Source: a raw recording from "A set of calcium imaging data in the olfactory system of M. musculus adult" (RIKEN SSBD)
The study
In vivo two-photon GCaMP imaging in adult mice of sensory neuron cell bodies, their axon terminals in glomeruli, and mitral/tufted cells, comparing activity during nasal airflow (natural breathing, artificial sniffing or continuous flow) and during odors at several dilutions.

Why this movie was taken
It is one trial of a series with odor 'Hex' (hexanoic acid or hexanal, 1:100, inferred from the label) under continuous or periodic (sniff-like) airflow; this one is labelled continuous, though the odor itself may be pulsed. Filmed are mitral/tufted cells of the olfactory bulb, inferred to be their dendrites in glomeruli; GCaMP variant not recorded. Both panels show the same 509 x 24 µm strip (0.66 µm per pixel, enlarged 3x). Top: GCaMP fluorescence in gray, lightly smoothed. Bottom: dF/F against the 47-52 s mean, blurred by 4 µm: black no change, red +30%, yellow +80%, white +150% or more, blue -25%, cyan -50%. 207 frames, 0.106 s apart, each the mean of 3 scans, cover 47.0-68.8 s of a 76 s recording. Odor time is not recorded; onset near 54 s is only inferred from sampled trials of the series. No breathing trace; no motion, bleaching or detector-offset correction.

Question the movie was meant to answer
Does fluorescence along the strip change around the presumed odor time under continuous airflow, and if so where, when and in which direction?

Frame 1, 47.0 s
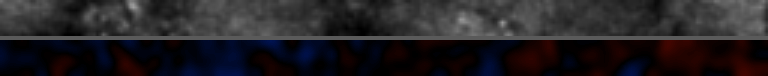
Mitral and tufted cells, the output neurons of the olfactory bulb, each send an apical dendrite into a glomerulus, where it branches into a tuft and receives glutamate from sensory axons that share one odorant receptor. GCaMP in these cells brightens as calcium enters during synaptic drive and spiking. Periglomerular and short-axon cells shape that drive through inhibition, so an odor can excite one glomerulus's output while suppressing another's. Sensory neurons are known from other work to respond to airflow pressure as well as odor, and sniffing normally packages input into rhythmic bursts. Continuous flow should weaken that packaging, so this trial asks how the output cells respond when Hex arrives without an imposed sniff rhythm.

At 47.0 s, within the reference period, the cells appear to be at rest. Diffuse fluorescence, probably dendritic neuropil, fills broad patches separated by darker gaps that could be glomerular borders, vessels or unlabelled tissue; a few bright specks may be dendrite segments or small processes. The dF/F map shows only weak, mixed departures in both directions, with a slight positive bias toward one end. One frame cannot separate spontaneous activity from noise or slow drift, and no strong, glomerulus-wide response is present.

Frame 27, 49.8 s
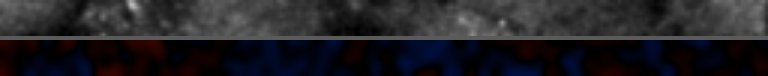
The mitral and tufted cells stay at baseline, with no glomerulus-wide response during these 2.8 s. Calcium-linked fluorescence wavers weakly in both directions. The patch at one end that looked slightly raised at 47.0 s falls just below its mean around 48.0-48.8 s, then returns close to it, so that early bias was a passing fluctuation rather than the start of a response or a steady drift. Elsewhere, weak rises and dips change place without building up in any one tuft, while the bright processes and dark gaps keep their layout.

Neighbouring dendrites sometimes waver together, which could reflect shared spontaneous sensory input or residual breathing-related drive, but shot noise and slight tissue movement could do the same. These cells need not be silent: because this period is itself the reference, steady firing driven by constant airflow would be absorbed into the baseline. Only a change from that level, up or down, could show here.

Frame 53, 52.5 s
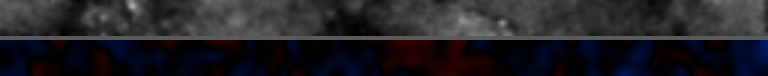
The mitral and tufted cells remain at baseline just before the presumed odor time: no tuft holds a rise or fall. What stands out is that the fluctuations are often shared across a whole patch of neuropil. The patch beyond the cluster of bright processes dips together at 50.7 s, rises together at 51.6 s and is back near or slightly below its mean by 52.1 s. The patch at the far end is low at 51.6 s, briefly higher at 52.1 s, and low again at 52.5 s, all within about 7% of rest.

Tufts in one glomerulus share sensory input and are coupled through gap junctions and glutamate spillover, so spontaneous drive could move them together. These patches fluctuate by about 2% of rest, roughly twice as much as the bright processes or the dark gap, and the processes typically shift by less than 0.2 µm. Part of the flicker is therefore probably real activity rather than movement. The opposite signs at 51.6 s also argue against a uniform brightness change. An odor response would have to outlast these swings.

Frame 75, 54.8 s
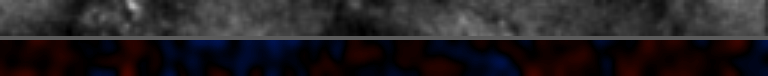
The mitral and tufted cells show no odor response yet, although the movie has passed the presumed onset near 54 s by about 0.8 s. Calcium-linked fluorescence keeps reversing. Much of the strip dips at 53.2 s, deepest in the patch past the central dark gap. The patch beyond the bright processes then rises at 53.7 s, falls back at 54.1 s, rises at 54.4 s and is low again at 54.8 s. None of this clearly exceeds the earlier flicker.

The dip at 53.2 s reaches only about -6% and is gone within half a second, too small and brief to read as inhibition shared across glomeruli. The bright processes neither move nor dim with it, and the patch at the opposite end is slightly raised, so a tissue shift or uniform brightness change explains it poorly; a chance or spontaneous lull fits better. At 54.8 s the far half is mostly slightly raised, but one frame cannot make that a response.

The silence does not rule out Hex sensitivity: odor may arrive later than inferred, and receptor transduction, synaptic drive and GCaMP's rise add further delay. Weak or balanced excitation and inhibition could also stay hidden.

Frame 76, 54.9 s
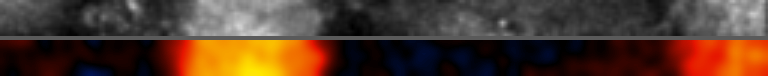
Mitral and tufted cell dendrites in two separate patches abruptly load with calcium, the first change far outside the earlier flicker. Between adjacent frames, about 0.1 s apart, the patch between the bright processes and the central dark gap goes from slightly below baseline to roughly +60-80%, and the far-end patch reaches roughly +40-50%. The first patch is about 85 µm wide at half its height, near the size of a mouse glomerulus, and stops at the dark gap. The neuropil between the two patches stays near baseline, with only weak dips that do not establish inhibition.

This selectivity suggests that Hex activated the receptors feeding these two glomeruli, whose sensory axons then drove the tufts with a synchronous glutamate burst, probably amplified by gap-junction coupling within each tuft. Movement is unlikely, since the bright processes and dark gap keep their places. The 0.9 s lag after presumed onset could include odor delivery. Persistence remains to be seen.

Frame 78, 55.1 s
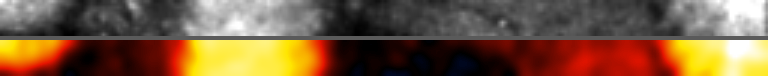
Mitral and tufted cells in more glomeruli join the response, each after its own delay, so Hex is recruiting a set of outputs in sequence. The first tuft patch climbs to roughly +100% by 55.0 s and then nearly levels off. The far-end patch overtakes it, with a core near or above +150%. At the opposite end, dendrites only slightly raised at 55.0 s jump to about +60-90% by 55.1 s, within a rounded border suggesting part of another glomerulus. Neuropil beside the far-end patch rises to only about +25-30%, while the middle stays near baseline.

The stagger of about 0.2 s probably reflects receptors of differing sensitivity crossing threshold as odor concentration builds, though local inhibition could also delay output. The weak region is separated from its strong neighbour by a less responsive gap, which favors modest drive of its own over simple spillover, but out-of-focus light could contribute. The early plateau might reflect feedback inhibition, a steadying calcium load or indicator limits.

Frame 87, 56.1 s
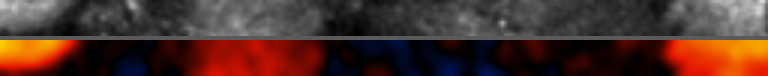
Mitral and tufted cells in the two leading tufts are driven a second time, while the late-joining tuft makes one large rise and fades. The first tuft dips from about +90% to +65% at 55.5 s, returns to nearly +80% at 55.7 s, then falls to about +20% by 56.1 s. The far-end tuft drops to about +40%, recovers above +100% at 55.8 s, roughly 0.6 s after its first crest, and falls to about +40% again. Renewed sensory input, from pulsed odor or breathing, fits this better than one fading burst. The late-joining tuft climbs to about +140% at 55.5 s and declines to roughly +60%, as receptor adaptation, fading drive or periglomerular feedback could produce.

The weak neighbor falls to baseline by 55.5 s while the far-end tuft still holds +40%, then returns to about +30%; that fuller cycle favors drive of its own. Between it and the middle, a wedge of neuropil brightens by about 20-30% at 55.3-55.5 s and is near baseline by 55.8 s, probably part of another glomerulus responding late and briefly. The bright processes keep their place and change little in brightness, so a focus shift is unlikely.

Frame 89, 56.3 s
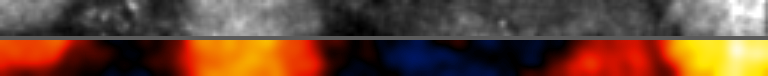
The two leading mitral/tufted tufts are driven a third time, so Hex input keeps arriving in waves about 0.6 s apart. The first tuft rises from about +20% to +45-55% in one frame, then holds. The far-end tuft makes its main gain a frame later, reaching about +90% with a core above +110%, and its weak neighbor rises from near baseline to about +25-30%. The late-joining tuft keeps falling, to about +40%.

Fast rises fit renewed sensory input, with feedback inhibition perhaps shaping the trough. Pulsed odor is the simpler source, because these tufts showed no such rhythm before the response, though breathing could still gate odor entry. The one-frame stagger, the opposite trend in the late tuft and the steady bright processes argue against a brightness or focus change. The weak neighbor again starts from baseline while the far-end tuft does not, as expected of a separately driven glomerulus. The middle's slight dip is within earlier flicker and does not establish inhibition.

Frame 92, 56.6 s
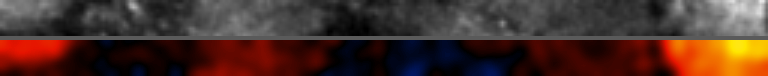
The third wave of mitral/tufted cell activity is already ending, and it ends in the same order it began. The first tuft falls steadily from about +50-60% to +10-15% within 0.3 s. The far-end tuft crests at 56.4 s, near +150% in its core, and only then drops to roughly +50-65%. The first glomerulus probably loses its drive slightly earlier, and falling sensory input or periglomerular feedback inhibition would both let calcium clear. Each loses about a quarter to a half of its signal per frame, a smooth decline that calcium clearance reported by a fast GCaMP could produce.

The weak neighbor again peaks with the far-end tuft at 56.4 s, yet loses proportionally more, from about +32% to +8%. Out-of-focus light from that tuft alone should scale with it, so weak drive of its own gains support. The late-joining tuft only drifts down to about +30%, with no sign of a new wave. The middle stays within its earlier flicker.

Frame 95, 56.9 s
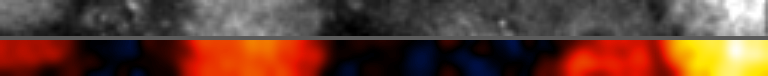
Mitral and tufted cells in the first and far-end tufts start a fourth wave of calcium, again with the first tuft leading. It waits at about +10-15% through 56.7 s, jumps to about +45-50% at 56.8 s and levels off. The far-end tuft, down to about +40% at 56.7 s, begins to recover at 56.8 s but makes its largest gain at 56.9 s, with its core near +150%.

The far-end crests now fall about 0.6 s apart, which strengthens the case for rhythmic drive. Pulsed odor is likelier than breathing-linked airflow alone, since no such rhythm was present before the response. The repeated lag may reflect different receptor sensitivity, sensory input timing or local inhibition.

The weak neighbor goes from baseline to about +30% as a rounded patch behind a dimmer gap, further favoring a weakly driven glomerulus of its own. The late-joining tuft sinks to about +20%, so the rhythm is not shared by all.

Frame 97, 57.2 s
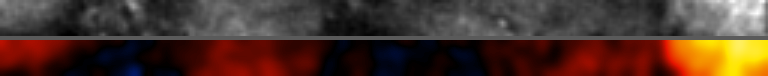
The mitral and tufted cells end their fourth wave in the order seen in the third: the first tuft fades while the far-end tuft is still at its peak. The first tuft slips from about +40-45% to +25-30% at 57.1 s and +12-14% at 57.2 s. The far-end tuft holds its core near +150% through 57.1 s, then drops to roughly +70-90%. This repeated order makes a consistent timing difference between the two outputs more likely than chance.

Their strength also diverges. The first tuft's successive crests shrink by about half, from about +93% through +77% and +52% to +44%, while the far-end crests slip only from about +100-108% to +93%. Receptor adaptation, synaptic depression or growing periglomerular inhibition could weaken the first glomerulus selectively, though indicator limits could hide part of the decline in the brighter one.

The weak neighbor again peaks and falls close in time to the far-end tuft, to about +15%, but its crests have not shrunk at all. The late-joining tuft stays near +20%, without a clear wave.

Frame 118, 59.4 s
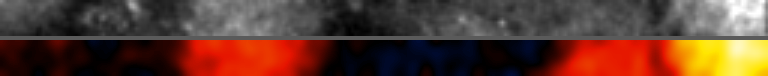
The mitral and tufted cells keep cycling more than 4 s after the response began, so Hex seems to sustain repeated drive, one wave about every 0.6 s. The first tuft crests near +35-40% (57.5, 58.1, 58.7 and 59.3 s) and returns to about baseline between waves. The far-end tuft cycles between roughly +30-35% and +85-95%, with a brighter core, and never empties fully. Its elevated floor probably reflects stronger drive or incomplete calcium clearance between waves.

The first tuft's crests shrink little now, so its early weakening has slowed, perhaps as adaptation approaches a steady state. At 58.6 s it is high while the far-end tuft is still low, which fits its lead of nearly 0.1 s. The weak neighbor cycles nearly with the far-end tuft but falls almost to baseline each time.

The late-joining tuft declines unevenly toward baseline; at most a ripple of a few percent remains, lowest when the far-end tuft crests, which could reflect lateral inhibition or later input. The middle now sits steadily about 3% below rest. Mild inhibition could cause that, but it is too small to be sure.

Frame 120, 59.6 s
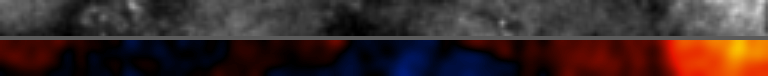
The mitral and tufted cells end another wave, and the first tuft again empties before the far-end tuft. The first tuft drops from about +30-35% to +15-20% at 59.5 s and is almost at baseline by 59.6 s, while the far-end tuft dims only modestly at first, then falls to roughly +45-55%. Because the two part ways within one frame and the bright processes stay in place, a uniform brightness or focus change is unlikely. The first glomerulus more likely loses sensory drive earlier, or its periglomerular inhibition cuts in sooner. Losing nearly everything in 0.2 s suits a fast GCaMP, and could also mean that firing falls below its resting rate.

The weak neighbor slips from about +32% to +20% at 59.5 s, then to about +11%, a larger fraction than the far-end tuft loses. Weak drive of its own explains that better than stray light. The middle stays about 3-5% below rest, as through the preceding waves, so this small dip does not mark the end of a wave.

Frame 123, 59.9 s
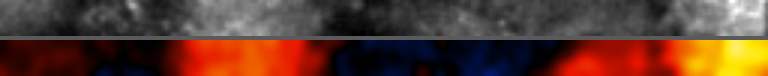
The mitral and tufted cells launch another wave about 0.6 s after the last, and the first tuft again leads. It bottoms out at about -5% at 59.7 s, climbs to about +15% at 59.8 s while the far-end tuft stays near +30-40%, and reaches about +40% at 59.9 s, when the far-end tuft jumps to about +70-105%. The same lead at both the start and end of waves suggests that the first glomerulus is earlier in each cycle, probably because its sensory input arrives sooner or inhibition shapes its output differently.

The weak neighbor falls to near baseline, edges up to about +10% at 59.8 s, then reaches about +25%, so it gains early in the wave while the far-end tuft has barely moved. That supports drive of its own.

The first tuft's troughs have sunk step by step, from about +20% early in the response to slightly below rest now, while the bright processes barely change. A growing inhibition, or loss of resting drive beneath the waves, fits that better than movement. The late-joining tuft still shows no clear wave.

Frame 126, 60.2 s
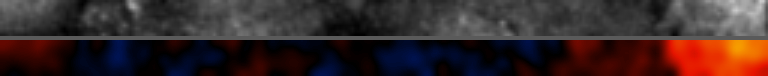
The mitral and tufted cells finish this wave too, and the first tuft again turns over before the far-end tuft. The first tuft is already fading at 60.0 s, from about +40% to +30%, while the far-end core rises to about +130%. Both then fall together, the first tuft through about +10-15% to baseline by 60.2 s and the far-end tuft to roughly +40-60%.

The first tuft's decline does not slow as it nears baseline, as passive calcium clearance toward its resting level should. Its cells may be relaxing toward a level below rest, if feedback inhibition or adapted input cuts their ongoing firing. The middle stays within about 5% of baseline and the bright processes stay in place, so neither a uniform brightness change nor movement explains it.

The weak neighbor reaches about +30% at 60.0 s, then falls to about +8%, in step with the far-end tuft. The late-joining tuft remains only slightly raised, without a clear wave.

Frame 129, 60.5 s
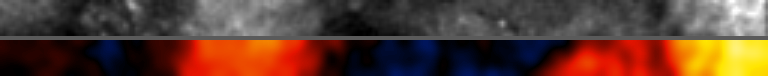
The mitral and tufted cells begin another wave, about 0.6 s after the last one started, and the first tuft leads again. It bottoms out slightly below baseline at 60.3 s, gains most of its rise in one frame to about +30% at 60.4 s, and then adds a little to reach about +40-45%. The far-end tuft also turns upward at 60.4 s, but makes its larger jump a frame later, to about +75-115%. Both probably receive the same rhythmic drive, which reaches the first glomerulus sooner or engages it more steeply.

The first tuft's crest is no lower than the last one, so adaptation or synaptic depression is not still eroding its output. The far-end tuft's trough is about +25%, lower than the +37% of four seconds earlier, and its crest is slipping too, so its response weakens slowly.

The weak neighbor climbs from near baseline to about +27% and has hardly weakened over the same waves. The first tuft's small undershoot returns while the bright processes stay in place, which makes a real dip below resting activity more likely than movement. The late-joining tuft nears baseline without a clear wave.

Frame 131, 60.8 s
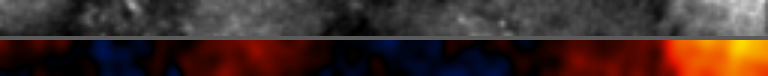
The mitral and tufted cells end this wave as they began it, with the first tuft ahead of the far-end tuft. The first tuft fades from about +40-45% to +25% at 60.7 s and +10% at 60.8 s, while the far-end tuft holds at about +75-120% through 60.7 s and only then drops to roughly +50-75%.

A lower threshold in the first glomerulus would explain only its early start: under a shared input, it should also make that tuft finish later. Leading at both ends looks more like a shift in time, of nearly 0.1 s, probably from earlier sensory input or from feedback inhibition cutting its drive short. Indicator saturation or slower clearance of a larger calcium load could also prolong the far-end crest.

The weak neighbor falls from about +27% to +11%, nearly with the far-end tuft. The middle stays weakly and patchily below baseline at both crest and decline, much as it has since about 56 s, so its small offset does not follow the waves. Mild sustained inhibition or slow drift could each explain it.

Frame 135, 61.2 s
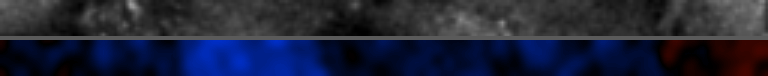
The mitral and tufted cells miss a beat: instead of the next wave, due near 61.0 s, calcium keeps falling in both rhythmic tufts. The far-end tuft drains smoothly from about +50-75% to only +3-6%, its lowest level since the response began, as expected if calcium clears without renewed drive. It falls at a similar fractional rate in earlier troughs, so clearance alone can account for those. Hex delivery may have ended after ten waves, roughly 6 s after the first response, though a paused breath would also fit.

The first tuft passes baseline at 60.9 s and sinks steadily to about -15%. This dip fills the same patch that Hex excited, stops at the dark gap and is clearly deeper than in the neighboring neuropil, while the bright processes stay nearly in place. Lingering periglomerular inhibition or adapted sensory axons probably suppress firing normally sustained by airflow.

A much shallower dip of about 5% spreads across the bright processes, the middle and the weak neighbor at the same moment. Broad mild inhibition or a slight brightness change could cause that, but neither would account for the first tuft's deeper fall.

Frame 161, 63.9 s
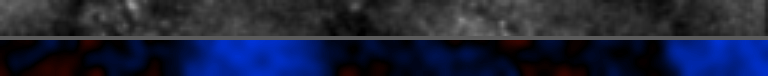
The mitral and tufted cells have stopped cycling and settled below their resting level, clearly so only in the two rhythmic tufts. No wave returns in 2.7 s, which favors the end of Hex delivery over one skipped breath.

The first tuft deepens to just over -20% by 62.0-62.5 s, then eases slightly to about -17 to -19% by 63.9 s. The far-end tuft crosses baseline near 61.4 s and sinks more slowly, to about -13 to -15%, perhaps because a larger calcium load must clear first. Sharp borders and near-baseline neuropil between them argue against movement or bleaching.

Airflow-sustained firing has probably been turned down, by adapted sensory axons, presynaptic inhibition of their terminals, or the cells' own afterhyperpolarization. In other mice, suppressed mitral/tufted calcium nearly always came with suppressed glutamate input (PMC8059884), which favors a presynaptic cause. The late-joining tuft stays near baseline despite its strong response, so excitation alone does not predict this suppression.

The middle and weak neighbor return to near baseline, so slow drift no longer explains the middle's earlier dips well.

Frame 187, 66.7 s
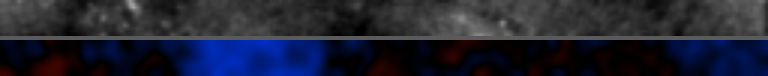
The mitral and tufted cells of the two rhythmic glomeruli now part ways: the far-end tuft climbs back toward its resting level, while the first tuft recovers only slowly. The far-end tuft rises from about -15% at 63.9 s to roughly -8% by 65.7 s and -6% by 66.7 s, with most of the gain between 64.5 and 66.5 s. The first tuft creeps from about -17 to -19% at 63.9 s to about -15 to -17% at 66.7 s, a small gain but a steady one.

The far-end glomerulus was driven harder yet sinks less and recovers sooner, so suppression does not simply scale with the calcium load before it. Recovery probably depends on each glomerulus's own sensory adaptation, lingering presynaptic inhibition or afterhyperpolarization. More than 5 s below rest is long for fast GABA-A inhibition alone, unless local interneurons keep firing.

Neuropil between the tufts only flickers around baseline, which still argues against bleaching, and no wave returns.

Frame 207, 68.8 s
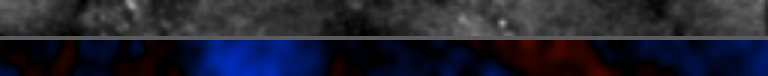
The mitral and tufted cells of the first tuft remain suppressed as the movie ends, almost 8 s after falling below rest, but they are slowly recovering, while the far-end tuft has nearly returned. The first tuft eases from about -15% to -12% within its sharp border, little more than half its deepest fall. The far-end tuft wavers at about -3 to -7%, nearly touches baseline at 68.5 s and slips back, so its recovery has slowed or stalled just short of rest.

Such lasting, glomerulus-specific suppression probably reflects slowly recovering sensory axons or sustained presynaptic inhibition, though this movie cannot separate them. Neuropil between the middle and the far end is about 5% above rest at 68.8 s. It has leaned slightly upward for the last few seconds, too weakly to count as a response.

Over the trial, Hex therefore had two signed effects: selective, partly rhythmic excitation from 54.9 s to about 61 s, then suppression confined mainly to the two rhythmic tufts. The rhythm appeared only with the odor response, which points to pulsed odor, although breathing was not recorded.

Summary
Mitral and tufted cells receive receptor-specific sensory input in glomerular tufts, where periglomerular cells shape it by inhibition; GCaMP reports the resulting calcium. From 47.0 to 54.8 s these cells only flickered around baseline. At 54.9 s calcium rose abruptly in the first tuft and the far-end tuft, and by 55.1 s in a late-joining tuft at the opposite end. The first and far-end tufts peaked near +100%, with a far-end core near +150%, and the late-joining tuft near +140%, while the middle stayed near baseline. A weak neighbor of the far-end tuft reached about +30%, and a wedge beside the middle brightened once at 55.3-55.5 s. The late-joining tuft then faded without clear waves. The first and far-end tufts and the weak neighbor made ten waves, one every 0.6 s, until about 61 s, probably because odor pulses renewed their sensory drive. The first tuft's crests fell by more than half over the early waves, and the far-end tuft's only slowly. Cycling then stopped, and the first tuft sank about 20% and the far-end tuft about 14% below rest. The far-end tuft had largely recovered by 68.8 s, but the first was still near -12%. Sensory adaptation or lingering presynaptic inhibition could explain this.

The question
Yes: fluorescence changes after the presumed odor time, in both directions and only in certain glomeruli. Excitation begins at 54.9 s and is clear at 55.1 s in three tufts, with weaker brightening in the neighbor of the far-end tuft; it persists rhythmically in two tufts and that neighbor, as at 56.9 and 60.5 s. Suppression follows from about 61 s in the two rhythmic tufts and is still present, though easing, in the first at 68.8 s. The middle falls only about 3% during the waves. A second continuous-flow trial repeats this pattern, starting about 0.4 s earlier. Neither shows a 0.6 s rhythm before or after the odor response, whereas the periodic-airflow trials do, so the waves probably come from pulsed odor rather than airflow. Landmark processes move less than about 0.5 µm and do not follow the waves, so movement is an unlikely source. Odor timing is still inferred, and no breathing trace proves the source.

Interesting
1. The first tuft leads the far-end tuft by nearly 0.1 s, at both the start and end of waves, in both continuous-flow trials. Earlier sensory input or faster feedback inhibition could make it lead; slower calcium clearance or indicator saturation could delay the far-end decline. Fairly sure of the lead, unsure of its cause. Test with faster imaging of axons and tufts, a breathing trace and GABA blockers.

2. Suppression outlasts excitation without scaling with it: the more strongly driven far-end tuft sinks less and recovers sooner. Recovery may be set within each glomerulus. In other mice, suppressed mitral/tufted calcium nearly always came with suppressed glutamate input (PMC8059884), which favors a presynaptic cause. Sure of the difference here, unsure of mechanism. Test by imaging sensory terminals and blocking GABA-B receptors.

3. Suppression may require both odor drive and airflow drive. In the periodic-airflow trials, airflow alone moves the first and far-end tufts and the middle by about 6-8%, but the late-joining tuft and weak neighbor by only 2-3%. Of these, only the two tufts excited by both are strongly suppressed after Hex, as if the odor removed airflow-sustained firing. This is suggestive, and only part of each glomerulus is visible. Test by imaging whole glomeruli while varying airflow and Hex concentration separately.

